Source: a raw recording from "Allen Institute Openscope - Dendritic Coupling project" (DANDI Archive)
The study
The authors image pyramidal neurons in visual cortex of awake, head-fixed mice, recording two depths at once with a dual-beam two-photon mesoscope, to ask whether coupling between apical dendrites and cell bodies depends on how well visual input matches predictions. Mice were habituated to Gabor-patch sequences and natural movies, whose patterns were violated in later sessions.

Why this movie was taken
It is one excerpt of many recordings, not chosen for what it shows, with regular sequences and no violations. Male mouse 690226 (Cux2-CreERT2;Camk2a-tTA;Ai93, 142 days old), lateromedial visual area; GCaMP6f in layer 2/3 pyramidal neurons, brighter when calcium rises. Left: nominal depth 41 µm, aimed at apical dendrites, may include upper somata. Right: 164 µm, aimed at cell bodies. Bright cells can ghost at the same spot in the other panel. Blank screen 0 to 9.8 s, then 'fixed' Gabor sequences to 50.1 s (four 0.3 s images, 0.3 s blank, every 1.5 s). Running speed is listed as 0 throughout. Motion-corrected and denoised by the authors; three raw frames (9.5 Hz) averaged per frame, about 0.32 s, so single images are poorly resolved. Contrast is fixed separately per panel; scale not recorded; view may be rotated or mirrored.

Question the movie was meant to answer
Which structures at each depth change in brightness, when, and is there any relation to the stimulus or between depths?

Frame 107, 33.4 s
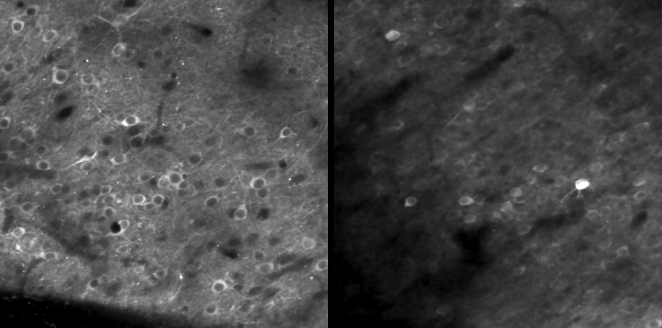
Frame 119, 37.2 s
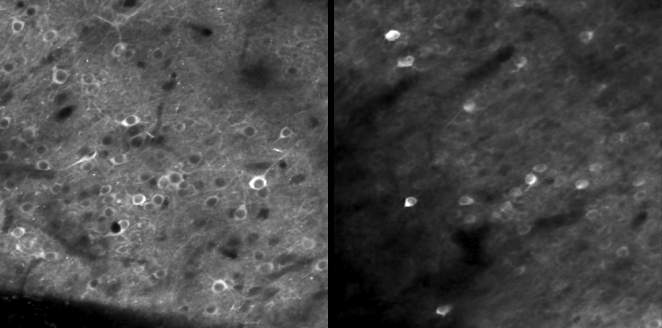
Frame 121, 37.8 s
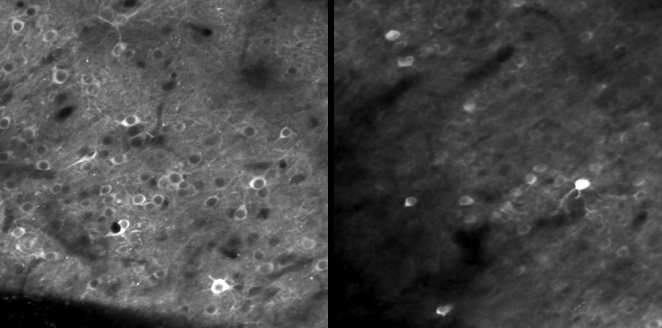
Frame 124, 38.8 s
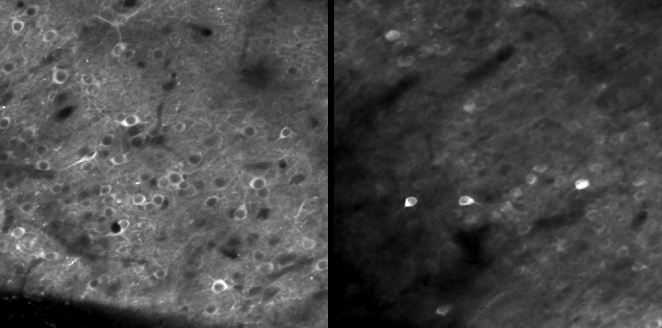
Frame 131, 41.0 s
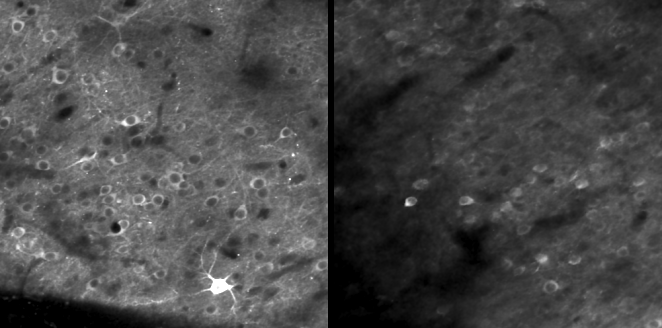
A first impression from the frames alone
A straight process appears to light before its soma, ahead of two separate bouts. At 31.2 and 32.8 s a faint straight line lies where this cell's process is later seen, while the soma is not clearly raised. The soma is visible by 33.4 s and peaks near 35.3 to 35.6 s. A similar faint line is present at 45.4 and 45.7 s with no soma visible, and soma and process are both lit by 47.0 s. A lead of about a second or more is too long to be the faster calcium rise of a thin dendrite during a single back-propagated burst. Subthreshold or local dendritic calcium building before somatic firing is one inference, and it bears directly on dendrite-soma coupling. Other explanations are a crossing process from another neuron, or a small focal shift that brings the process into the plane before the soma. The early lines are near the limit of visibility.

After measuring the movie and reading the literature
Denoising may make a dendrite seem early
A thin nerve-cell branch seems to glow up to three seconds before its cell body fires, but in one of two bouts the cell body brightens too, and in the other the glow begins about 30 raw frames early, as a faint pre-glow does on average before sudden brightenings in all six recordings, so future signal leaking back through noise-removal software is the likeliest cause.

The test that would settle this, the same traces before denoising, cannot be run here. What follows narrows the claim.

The reader saw a straight process of one deep layer 2/3 cell faintly lit before its soma, ahead of two bouts. The line is there: ridge height goes from 0.007 to 0.025 before bout 1 and from 0.007 to 0.019 before bout 2. The process-only lead holds in one bout of two. Before bout 1 the soma rises in the same frames (0.028 to 0.060, frames 97-100). Before bout 2 the process reaches 5-7% of its peak while the soma adds almost nothing until frame 147. The large rises are simultaneous in both.

The bout 2 ramp starts 9-10 display frames, about 30 raw frames, before its jump. I aligned every abrupt onset after a quiet period, without reference to this cell. Of 701 events, 558 step upward at that lag against 321 in a control window, and the mean step is above zero in 11 of 11 panels with enough events, across six movies and four mice. Jittering the alignment removes the sharp step. In four movies tested the edge sits at frame -9, including the single 11.2 Hz movie: fixed in frames, not seconds. That is what a sliding computational window does. The record says the movies are denoised, and known denoisers predict each frame from past and future frames; the algorithm and its window are inferred. Our own three-frame averaging can smear only one display frame.

Several measurements go against a simple version. In 143 of 701 events there is no upward step. This cell's soma shows none before bout 2 (-2.6% against +5.6% in the process), so leakage would have to be uneven within one cell, which I did not test in other soma-process pairs. Before bout 1 the precursor is 44% (process) and 27% (soma) of the first jump, too big for leakage averaging 1.7% in this panel; a small real event shared by soma and process is likelier there. The last frames before each jump also grow faster than a fixed step. Sharpness fell about 12% between frames 60-97 and 98-106 but was steady afterwards, and no lateral drift was found.

The nearest paper opened, Kay (PMC9249232), warns in general that temporal denoising can bias temporal inferences. I found no printed measurement of this pre-echo, in a narrow search.

Conclusion: a real faint line, no lead in bout 1, and a bout 2 lead most likely (about 80%) made by denoising. Genuine dendritic calcium remains possible at about 6%.

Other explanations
1. Genuine local or subthreshold dendritic calcium before somatic firing. For: bout 2 shows +5.6% in the process with -2.6% in the soma. Against: 1 of 2 bouts only, and its onset falls at the -10/-9 frame edge shared by other cells and mice. About 6% as the main cause of the bout 2 lead; a small contribution is not excluded.

2. Small real events shared by soma and process. For: both rise at frames 97-100, by 18-25% of the frame-108 peak, too large for leakage. This is the likeliest account of most of the bout 1 precursor (about 70%), and it gives no dendritic lead. For bout 2, about 5%.

3. Soma rise masked by the bout 1 decay tail or by neuropil subtraction. For: soma residuals shift with fit window. Against: even the most favourable window gives at most 0.4% before frame 147. About 5% for bout 2.

4. Crossing process of another neuron. Against: same ridge, and main rise simultaneous with the soma. No z-stack to test it. About 2%.

5. Focal or lateral shift. Against: no lateral shift, and sharpness is steady from 98 to 149. For: sharpness was about 12% higher in 60-97. Small axial shift untested. About 2%.

6. Crosstalk: the left-panel soma position rises by only about 0.02 at bout 1. Under 1%.

7. Our own averaging, gamma or excerpting: see tried_and_rejected. Under 1% for a lead of 9-10 frames.

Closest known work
Nearest opened: PMC9249232 (Kay 2022, by keyword). It warns that a denoiser with access to several time points may bias the temporal domain and might be avoided when testing temporal hypotheses. Same principle; in what I read it does not measure a pre-event step in calcium movies.

PMC10555843 (SUPPORT, opened): DeepInterpolation and DeepCAD-RT predict a frame from past and future frames and become biased when dynamics are fast for the frame rate; SUPPORT itself takes 30 previous and 30 next frames. Same mechanism; no event-aligned pre-echo in the parts read.

PMC11519979 (DeepVID v2, by keyword): uses frames around the target; voltage imaging.

PMC6974354 (Francioni 2019, by keyword; abstract): soma and tuft signals highly coupled in layer 5; different layer, and no seconds-long lead in what I read.

PMC8833814 (Lecoq 2021, DeepInterpolation): not available.

Left as new, if anything: the measured frame-locked step in these particular files. The literature search was narrow.

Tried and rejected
Could our processing have made it? Averaging three raw frames smears an abrupt rise over one display frame, not nine or ten; fixed contrast and gamma were inverted before measuring; excerpting does not move events in time. The authors' denoising, applied before we received the data, could have produced it.

Template regression gave 0.43 outside the soma for bout 1 but only 0.12 for bout 2, and a control comparison (88-96 against 78-86) gave 0.15, so it does not support the bout 2 line; whole-window projection was noisy (sd 2.7% of peak). I rely on the ridge measure.

Whether elongated structures leak more than round ones: no consistent difference, with only 13 and 3 elongated events in the main movie.

The first alignment's baseline window ended near the step, so it was repeated with frame differences and shifted surrogates, a location bootstrap and resampling by onset frame. One panel (15985324 left) had 2 events and was left out of the panel count but is included in the 701.

Not run or not possible: non-denoised data, full session, z-stack, axial position, an after-event mirror step, soma-process pairs in other cells.

